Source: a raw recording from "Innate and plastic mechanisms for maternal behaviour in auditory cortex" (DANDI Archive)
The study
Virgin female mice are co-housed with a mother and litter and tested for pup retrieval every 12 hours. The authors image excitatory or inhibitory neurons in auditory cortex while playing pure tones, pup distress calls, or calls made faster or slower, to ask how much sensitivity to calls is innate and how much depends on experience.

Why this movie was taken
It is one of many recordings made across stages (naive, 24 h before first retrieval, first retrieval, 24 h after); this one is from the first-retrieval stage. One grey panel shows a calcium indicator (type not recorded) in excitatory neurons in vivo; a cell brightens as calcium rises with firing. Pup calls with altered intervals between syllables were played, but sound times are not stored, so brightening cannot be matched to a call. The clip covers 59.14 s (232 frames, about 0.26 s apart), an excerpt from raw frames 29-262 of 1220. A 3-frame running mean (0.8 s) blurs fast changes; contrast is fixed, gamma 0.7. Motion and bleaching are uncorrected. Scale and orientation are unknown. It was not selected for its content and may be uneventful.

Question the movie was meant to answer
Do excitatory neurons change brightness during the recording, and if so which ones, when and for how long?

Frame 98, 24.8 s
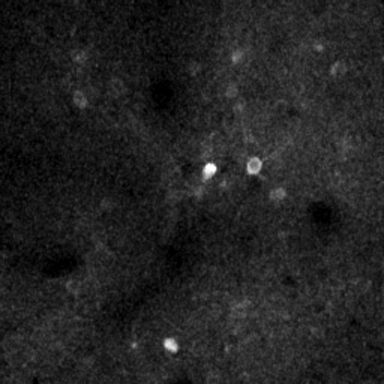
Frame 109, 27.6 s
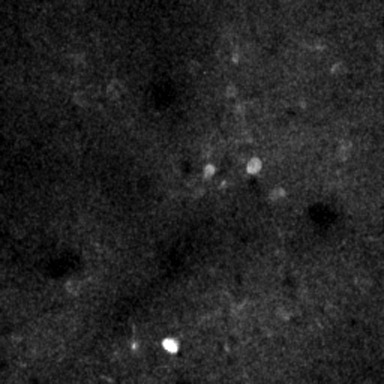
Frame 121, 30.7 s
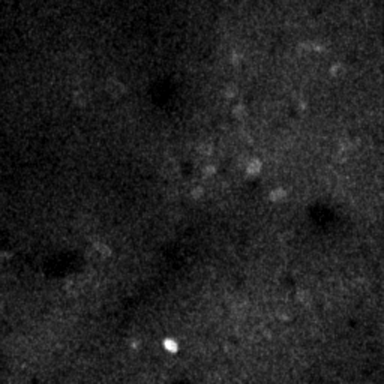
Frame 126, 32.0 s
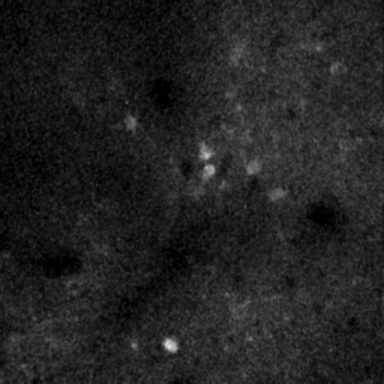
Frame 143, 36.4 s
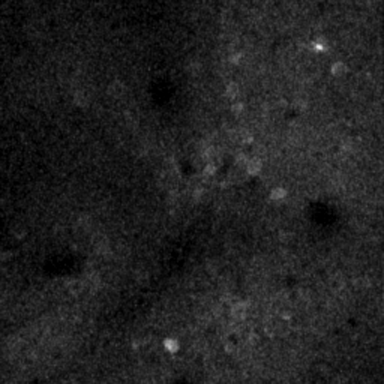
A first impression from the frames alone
Soma lights as a ring and its centre catches up a second or more later, at three events that start from low calcium. Seen: the soma is a clear ring at 24.8, 40.5 and 50.7 s, and its centre is filled by 26.9, about 42 and 52.2 s. The 8.2 s burst, which started from a still-raised soma, shows no ring. Inference: the nucleus probably contains indicator that loads with calcium late and retains it, so nuclear signal would depend on recent firing history. The missing ring at 8.2 s fits a nucleus still loaded from the first burst, but display saturation could also hide it. Alternatives: slow buffering, or altered kinetics in an over-expressing cell, since nuclear filling is a known sign of heavy indicator expression.

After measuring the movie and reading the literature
Cell rim brightens before its centre, probably nucleus
In 9 of 10 bursts of one auditory cortex neuron, the outer part of the cell body brightened ahead of the centre, which is probably the nucleus and caught up over the next second or two, as is already known for calcium spreading into a nucleus.

When a cortical neuron fires, calcium enters through the surface membrane. It must cross the cytoplasm before it reaches the nucleus, which fills much of the cell body. If the nucleus contains indicator, the soma should light first as a ring. The question was whether the ring seen here is real and whether it depends on recent firing.

Three things could not be tested: no marker shows that the centre is nucleus, raw unclipped frames were not available, and only 232 of 1220 frames were seen. What follows is about one neuron.

The ring is real. At the three named onsets the centre/rim ratio falls to 0.65-0.81 with no clipped pixels. Over two recordings of the same neuron it falls at 9 of 10 onsets. Two of the nine are weaker, because the two halves of the rim also shift. Simulated bursts in which rim and centre share one time course, passed through the same averaging, clipping and gamma, never lower the ratio below 0.86 of its starting value, whereas the four onsets in this movie reach 0.58-0.73. Image movement is ordinary and the neighbouring soma is steady. The running mean and the excerpt therefore did not make the ring.

How late the centre is remains less certain. By ratio it catches up in 1.3-2 s, and a lag of 1.0 s fits the main movie better than none, rms 108 against 308. But the half-rise differs by only 0.08 s at 25 s. The half-fall lags of 0.86-1.26 s in this movie come from events with clipped peaks, and the two never-clipped small events give only 0.21 and 0.16 s and almost no hysteresis.

The idea that a loaded nucleus abolishes the ring is not supported. At 8.2 s the ratio also falls, from 1.66 to 1.22, before clipping hides the soma. In the second recording a rise from a raised level falls from 1.58 to 1.17, though another, at frame 121, does not fall. A raised centre hides a ring by simple addition.

Other neurons lean the same way, but the control is biased too, so nothing wider is claimed.

The likeliest cause is late spread of calcium into an indicator-containing nucleus. Slower indicator kinetics in a nucleus-filled cell cannot be excluded; nucleus-filled cells are a known sign of heavy GCaMP expression. Late nuclear calcium is already published for cultured hippocampal neurons, although uncaging found no envelope delay. The record does not mention it and the source paper could not be opened.

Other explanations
1. Averaging, clipping or gamma (about 3% for the ring): the simulated null does not give it. These do bias peak and half-fall values.
2. Movement or focus (about 3%): ordinary shifts and a steady neighbour. Burst-locked z motion was not testable.
3. Slower indicator kinetics or binding in the nucleus, or an over-expressing cell, as the main cause (about 12%): cannot be separated from calcium diffusion here. The resting centre is not dark, which fits indicator in the nucleus; out-of-focus cytoplasm could also give that.
4. Distinct history-dependent loading (about 6%, an add-on to the main explanation, not exclusive): the lag model under-predicts the centre at frame 32 (3305 against 3911) and at frame 121 of rec_15981040 (2510 against 2875), and there is no onset drop at 121. Against it: the model also under-predicts a low-start event (frame 109, 1086 against 1302), and two raised-start onsets do show the drop.

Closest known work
Nearest, passages read: PMC9795003, cultured hippocampal neurons, Fura-2. Nuclear calcium rises later than sub-membrane calcium; peak flux at 0.6 s in the nucleus against 0.2 s elsewhere. Same order and similar scale; differs in being in vitro, a dye, and evoked. What is left as new is only an in vivo cortical example in one cell.
Passages read: PMC1950097, hippocampal neurons: calcium crosses the nuclear envelope with no measurable delay. Agrees that the nucleus follows somatic calcium; its near-identical kinetics do not match the lag here.
Passages read: PMC9699699, nucleus-filled GCaMP neurons in mouse cortex in vivo, with altered responses; no rim-to-centre timing in the passages read.
Abstract only: PMC10765503, nuclear and cytosolic calcium rhythms in SCN neurons, circadian timescale.

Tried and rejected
- First crop missed the soma, redone in a check. Registration failed on a library argument, redone in a check.
- Automatic event table mixes clipped events and off-centre masks and was truncated; not used.
- Half-time script stopped after one event; redone for all ten onsets.
- Population claim dropped: the half-rim control is biased.
- Within the target cell, left/right rim halves also shift at some onsets (frame 68: 1.00 to 0.71; frame 108: 1.29 to 0.81), so those two ratio drops are weaker evidence than the others.
- Two further papers requested by id were not in the open collection.

